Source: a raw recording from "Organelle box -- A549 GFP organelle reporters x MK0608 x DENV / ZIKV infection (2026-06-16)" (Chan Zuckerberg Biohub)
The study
Live human lung adenocarcinoma A549 cells, each well carrying one GFP organelle marker and one mCherry virus reporter, were filmed with or without dengue or Zika virus, and with MK-0608 (an inhibitor of viral genome replication) or its solvent DMSO.

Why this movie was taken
It is one of nine fields of well B2, the uninfected control given 30 µM MK-0608; with this marker there are also uninfected DMSO, dengue plus DMSO and dengue plus MK-0608 wells. Top left: GFP-TOMM20 (mitochondrial outer membrane). Top right: label-free phase, one plane. Bottom left: mCherry reporter pAL40, a dengue infection sensor; from general knowledge, not the record, such sensors sit in the endoplasmic reticulum and move into the nucleus when cut by viral protease. Bottom right: merge, GFP green, mCherry magenta. Spinning-disk confocal, 0.353 µm per pixel, four frames at 0, 6, 12 and 18 h after the first; time of drug addition is not given. GFP is a maximum projection that may miss part of the cell depth. Fluorescence is shown with gamma 0.7 and fixed contrast, and may saturate; bleaching, drift and focus are uncorrected. Cells can move, divide or detach unseen between frames.

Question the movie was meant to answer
Without virus but with the drug, what do the mitochondria, the sensor's distribution and the cells look like over 18 h, and does anything change?

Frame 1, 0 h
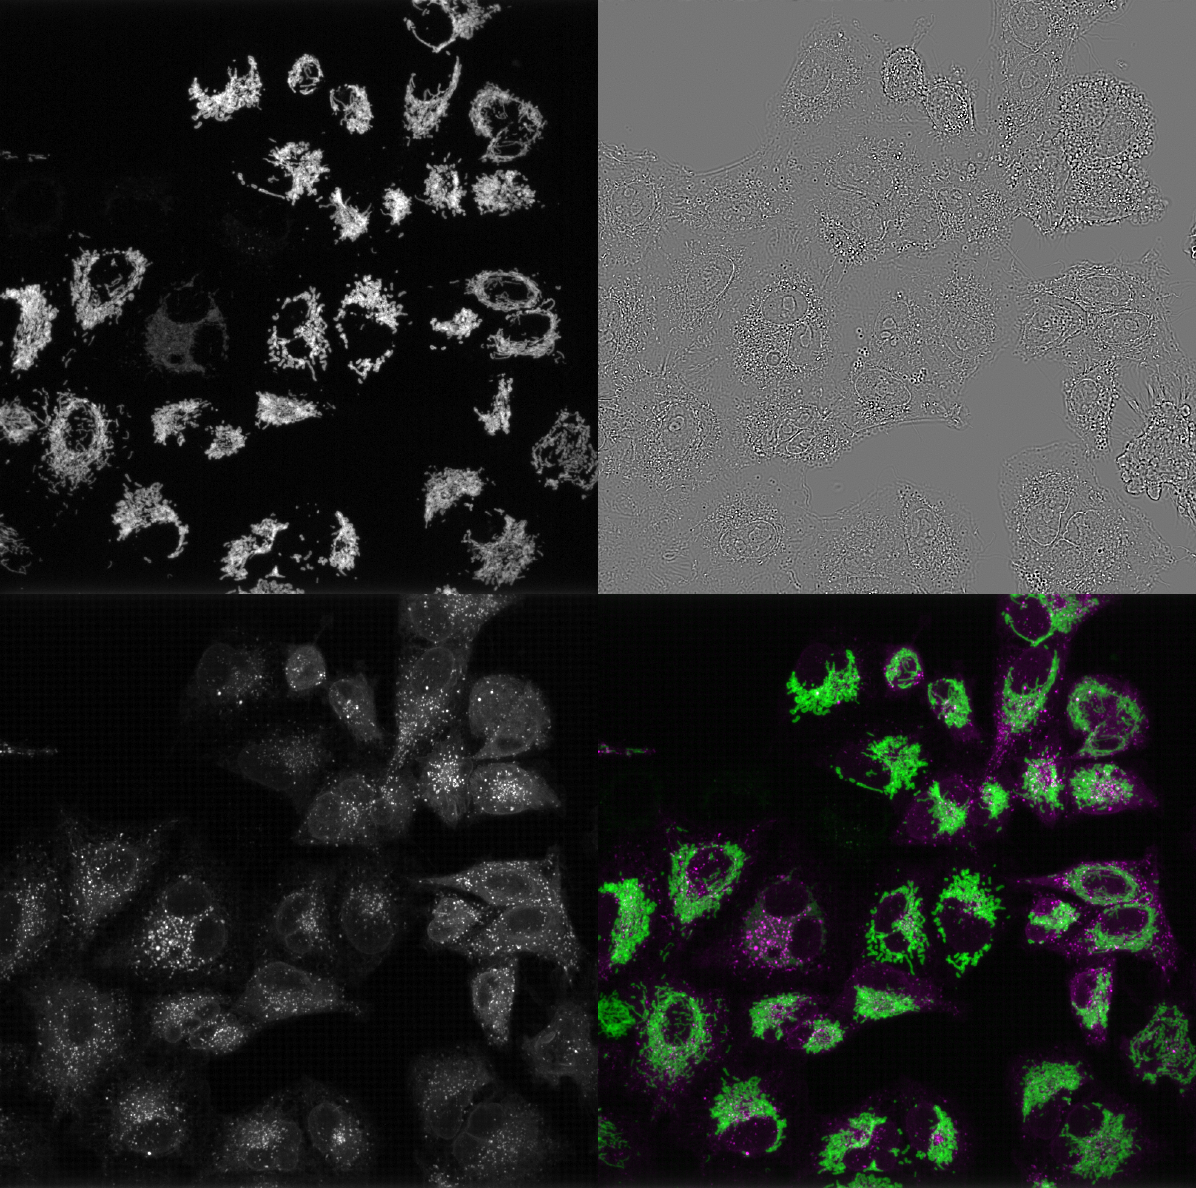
These A549 cells carry two readouts that infection could disturb. GFP-TOMM20, part of the import machinery in the mitochondrial outer membrane, shows how fusion, fission and microtubule transport shape the mitochondria, but not how well they respire. The dengue sensor should stay out of the nucleus unless viral protease cuts it. MK-0608, 7-deaza-2'-C-methyladenosine, blocks the viral RNA polymerase. With no virus here, the well tests the drug's own effect on the host, including possible mitochondrial stress: related 2'-C-methyl nucleotides are poor substrates of the mitochondrial RNA polymerase, but stop its transcripts once incorporated (PMC3499576).

At this first time point most cells look viable: they are spread and attached, in patches with open space between them, and a few are compact and rounder. Two of these touch and could be recent daughters. Mitochondria form dense networks of short rods and tubules, ringing the nucleus or massed on one side of it, with a few strands reaching outward. One cell has dim GFP in a fine, dense network and two nuclei, each with a prominent nucleolus in phase; other cells have almost no GFP, so marker expression varies. The sensor fills the cytoplasm and outlines nuclear envelopes, as an ER-anchored protein would; nuclei are dimmer than the thick cytoplasm beside them, though about as bright as the thin cytoplasm of some flat cells, as expected without protease. Its bright puncta are probably lysosomes holding acid-resistant mCherry, or aggregates. Because the time of drug addition is unknown, this may not be an untreated baseline.

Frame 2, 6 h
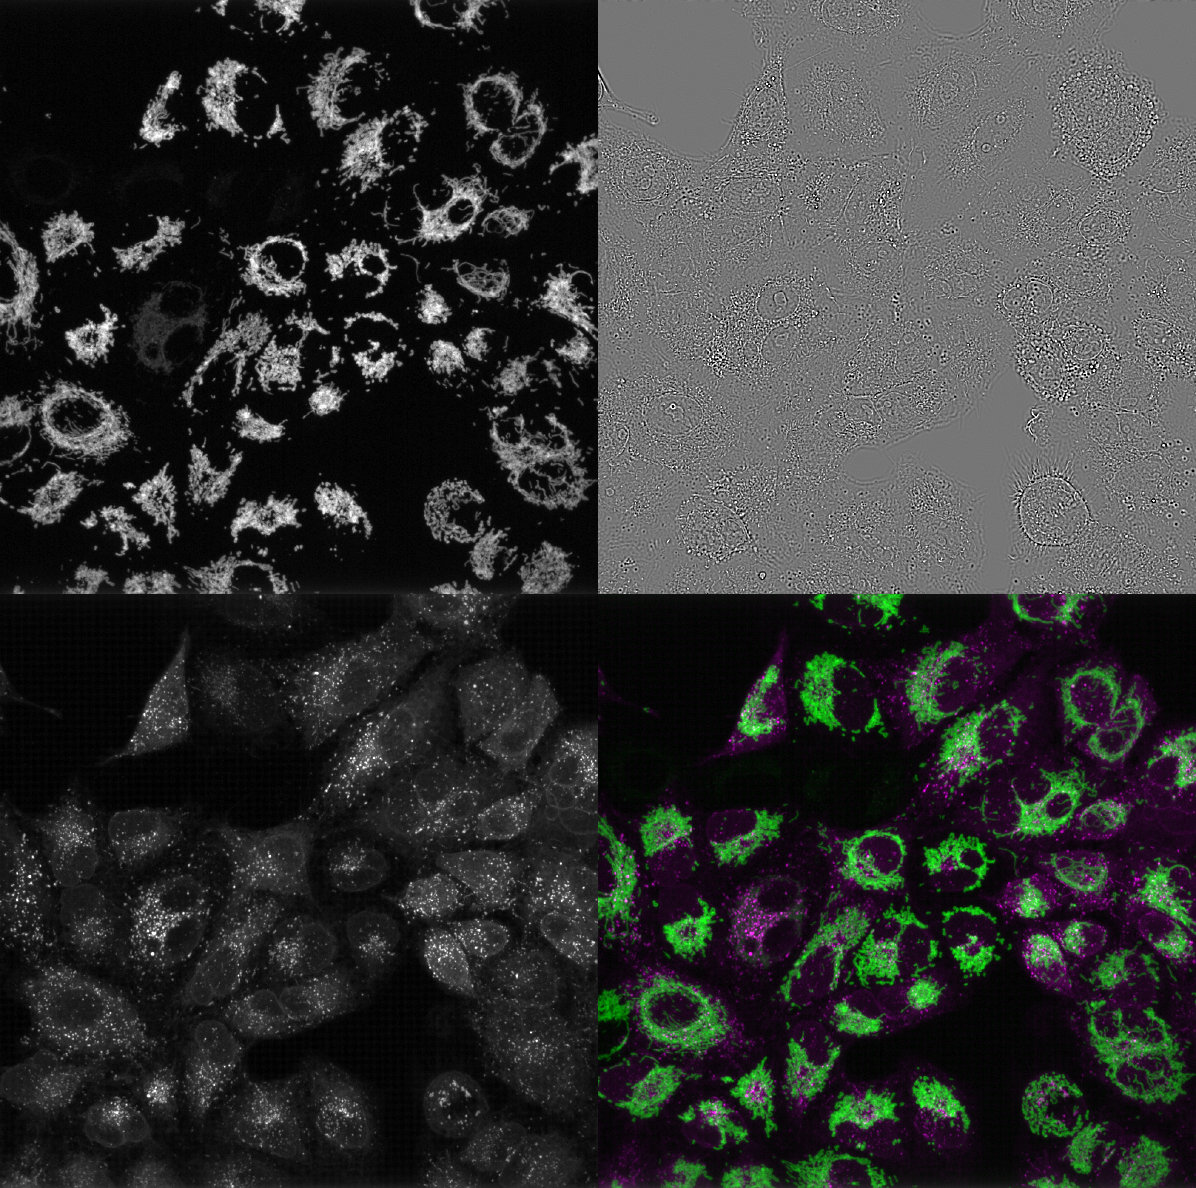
The cells keep migrating and at least one is dividing, which argues against strong acute toxicity or a complete cell-cycle block from MK-0608. The open space has halved, from about 18% to 9% of the field, and more GFP-positive cells are in view. Near the lower right edge a cell has rounded to about 25 µm across, held by retraction fibres. It shows no nuclear envelope outline, unlike its neighbours; its short, separate mitochondria and sensor puncta surround a clear centre crossed by a bar of coarse texture in phase, probably the chromosome plate. This fits metaphase, when mitochondria are normally fragmented (PMC3542011). At the central edge of the sheet, two abutting cells lie where one probably sat at 0 h, possibly daughters. How much of the increase is division and how much migration cannot be said, and few cells can be matched across the 6 h gap.

Interphase mitochondria have not shifted together. Many cells keep dense perinuclear rods, while several toward the right have long, fine tubules, so fusion and fission are balanced differently from cell to cell, without general fragmentation or collapse. The dim-GFP cell has stayed put, still attached with both nuclei, which fits stable low expression better than dying.

The sensor remains cytoplasmic and punctate, with nuclei outlined rather than filled, so there is no sign of cleavage.

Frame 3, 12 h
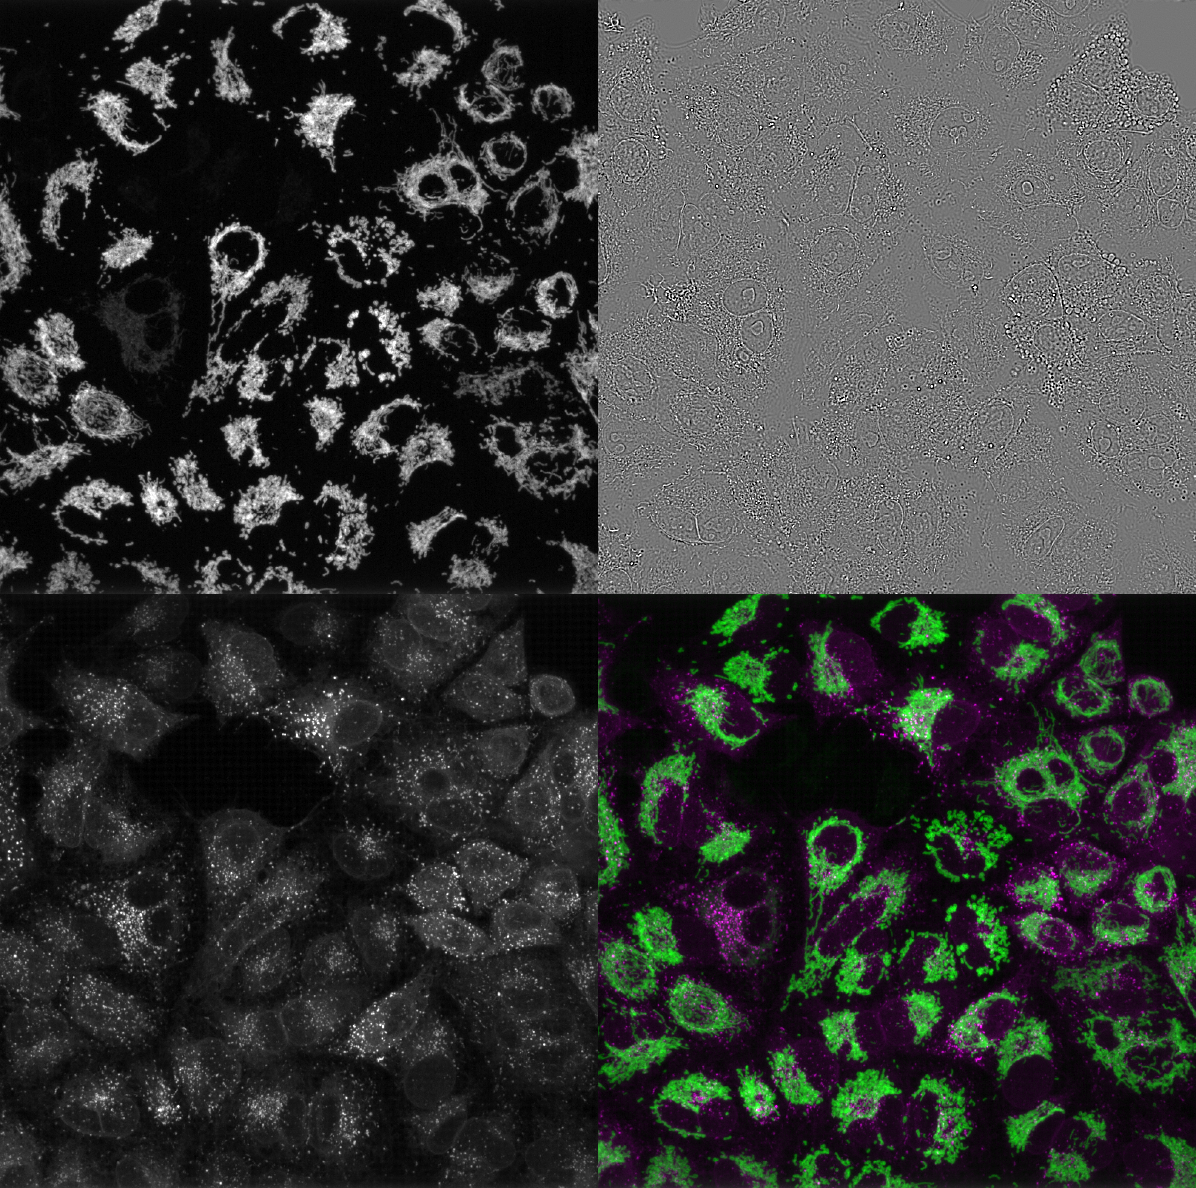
The A549 sheet keeps closing: cells have spread, migrated or divided into the two large open areas seen in phase at 6 h, and only a corner at upper right is still clearly bare. The sensor-dark patch that remains has cell texture in phase and only traces of GFP, so cells expressing little of either marker probably occupy it. The mitotic-looking cell at lower right is no longer round. Spread cells now lie on either side of its place, as respread daughters would, but their identity is not proven.

Mitochondria have changed in only a few cells. In one of two neighbours near the centre, probably the upper of a pair seen at 6 h, the compact cluster of rods has scattered into rounder, more separate units, suggesting fission and dispersal. The lower neighbour also holds thick, clumped mitochondria, but they were about as thick at 6 h, so new swelling is not established. Local stress, high TOMM20 expression, normal variation or a drug effect could explain this; most other cells keep rods, and some keep long tubules, so it is not a population-wide response. The dim-GFP cell persists, with its mitochondria spread more widely around its two nuclei.

The sensor remains cytoplasmic and punctate, outlining nuclei without clear nuclear accumulation, as expected without viral protease. One upper cell holds unusually coarse sensor puncta.

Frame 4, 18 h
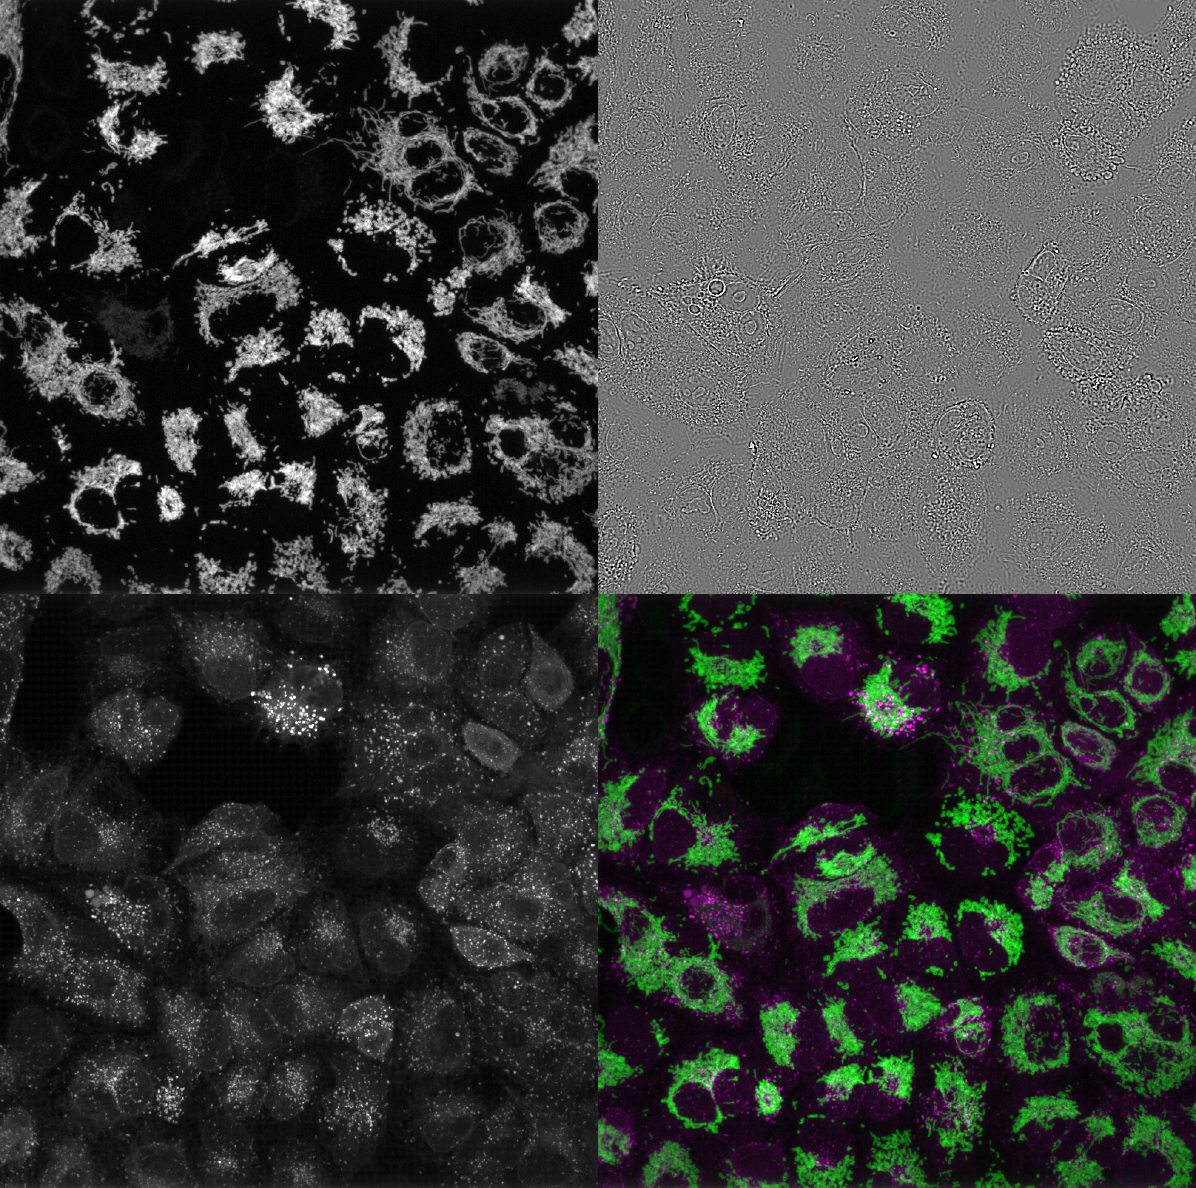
The A549 sheet stays alive and motile to the end. Cells have taken over most of the last open corner, and a single mitochondrial mass low in the sheet has given way to two adjacent ones, possibly daughters of an uncaught division.

The rounding seen at 12 h has not spread. In what is probably the lower of the two central cells, the clumps have become a denser, slightly thinner bed of short rods, while the upper cell keeps round, separate mitochondria. This suggests local, partly reversible remodelling, although some MK-0608 effect cannot be excluded. Long tubules persist in cells to the upper right.

The dim-GFP cell may now be under stress: its mitochondria cover about a fifth less area than at 12 h, and phase shows contracted edges and new vacuole-like bodies. Round bodies about 3 µm across at the same margin are filled with sensor signal, so they are probably swollen endolysosomes or autophagic vacuoles that have taken up the reporter. Both nuclei are still there, so low expression and stress may coexist.

Sensor puncta have enlarged in one upper cell, probably through lysosomal accumulation or aggregation. A few compact cells have smoother, brighter sensor, but their nuclei are still somewhat dimmer than their own cytoplasm, so this fits cell thickness and expression level, not cleavage; elsewhere nuclei are outlined, not filled. This field alone cannot assign any of these changes to the drug.

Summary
Fusion, fission and microtubule transport shape the mitochondria of these uninfected A549 cells, while the dengue sensor, lacking viral protease, should stay outside the nucleus. At 0 h the cells formed loose patches, mostly with perinuclear networks of short rods and tubules, and sensor in cytoplasm, nuclear envelope and puncta. By 6 h the open space had halved, and one rounded cell had no nuclear outline, fragmented mitochondria and a probable chromosome plate, so it was almost certainly in mitosis. By 12 h the sheet was nearly closed and that cell was no longer round; spread cells flanked its place. One central cell's mitochondria had scattered into round, separate units, beside a neighbour with thick, clumped ones. By 18 h the neighbour held a denser bed of rods, the first kept round mitochondria, and the change had not spread. Other cells kept rods or long tubules throughout. The binucleate dim-GFP cell persisted, but at 18 h it had contracted and held vacuoles, with sensor-filled bodies at the same margin. The sensor never filled nuclei. Division contributes to the filling, but its share relative to migration is unknown.

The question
The movie answers this largely for appearance. In all four frames most mitochondria stay rod-like or tubular, with no field-wide change in their thickness or elongation; the sensor is cytoplasmic and punctate, with nuclei outlined and not filled; and the sheet goes from about 18% open to nearly closed without widespread death. The changes are local: round or clumped mitochondria in two cells (12 h, rounding persisting in one at 18 h), coarse sensor puncta in one cell (12 and 18 h), and contraction with vacuoles in the dim-GFP cell (18 h). Compact cells with smoother, brighter sensor occur at 0, 12 and 18 h and still show nuclei somewhat dimmer than their cytoplasm, so they do not suggest cleavage.

Two fields of the uninfected DMSO well also fill in, and contain mitotic cells, cells with round mitochondria, cells with coarse sensor puncta and a large cell with two nuclear gaps, so none of these features requires the drug. In a dengue plus DMSO field the sensor fills most nuclei by 12 to 18 h, so the absence here is meaningful. A small drug effect is not excluded, because few fields and one well per condition were compared, the time of drug addition is unknown, and morphology cannot exclude impaired respiration.

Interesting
1. The dim-GFP cell holds two nuclei, each with a nucleolus, in all four frames. Failed cytokinesis or cell fusion could explain this; confidence in the two nuclei is high, in the cause low. A tubule-rich area at upper right has two nuclear gaps at 12 h and three at 18 h, which may be overlapping cells. DNA and membrane labels with frames every 10 min would test both.

2. Mitochondria became rounder and scattered in one cell while its neighbour's were clumped. Local stress or normal variation are guesses; the shape change is fairly clear in the first, but identity is inferred in both and true swelling is not shown. Dense imaging with a membrane-potential dye, in drug and DMSO, would test this.

3. An upper cell's sensor puncta were already large at 12 h and larger at 18 h, if it is the same cell, and micrometre-sized bodies in the dim-GFP cell filled with sensor by 18 h. This could mean lysosomal storage, slowed degradation or reporter aggregation. The enlargement is fairly sure, the cause unknown. LAMP1 co-labelling, a pH-sensitive tag and an ER marker would distinguish these.

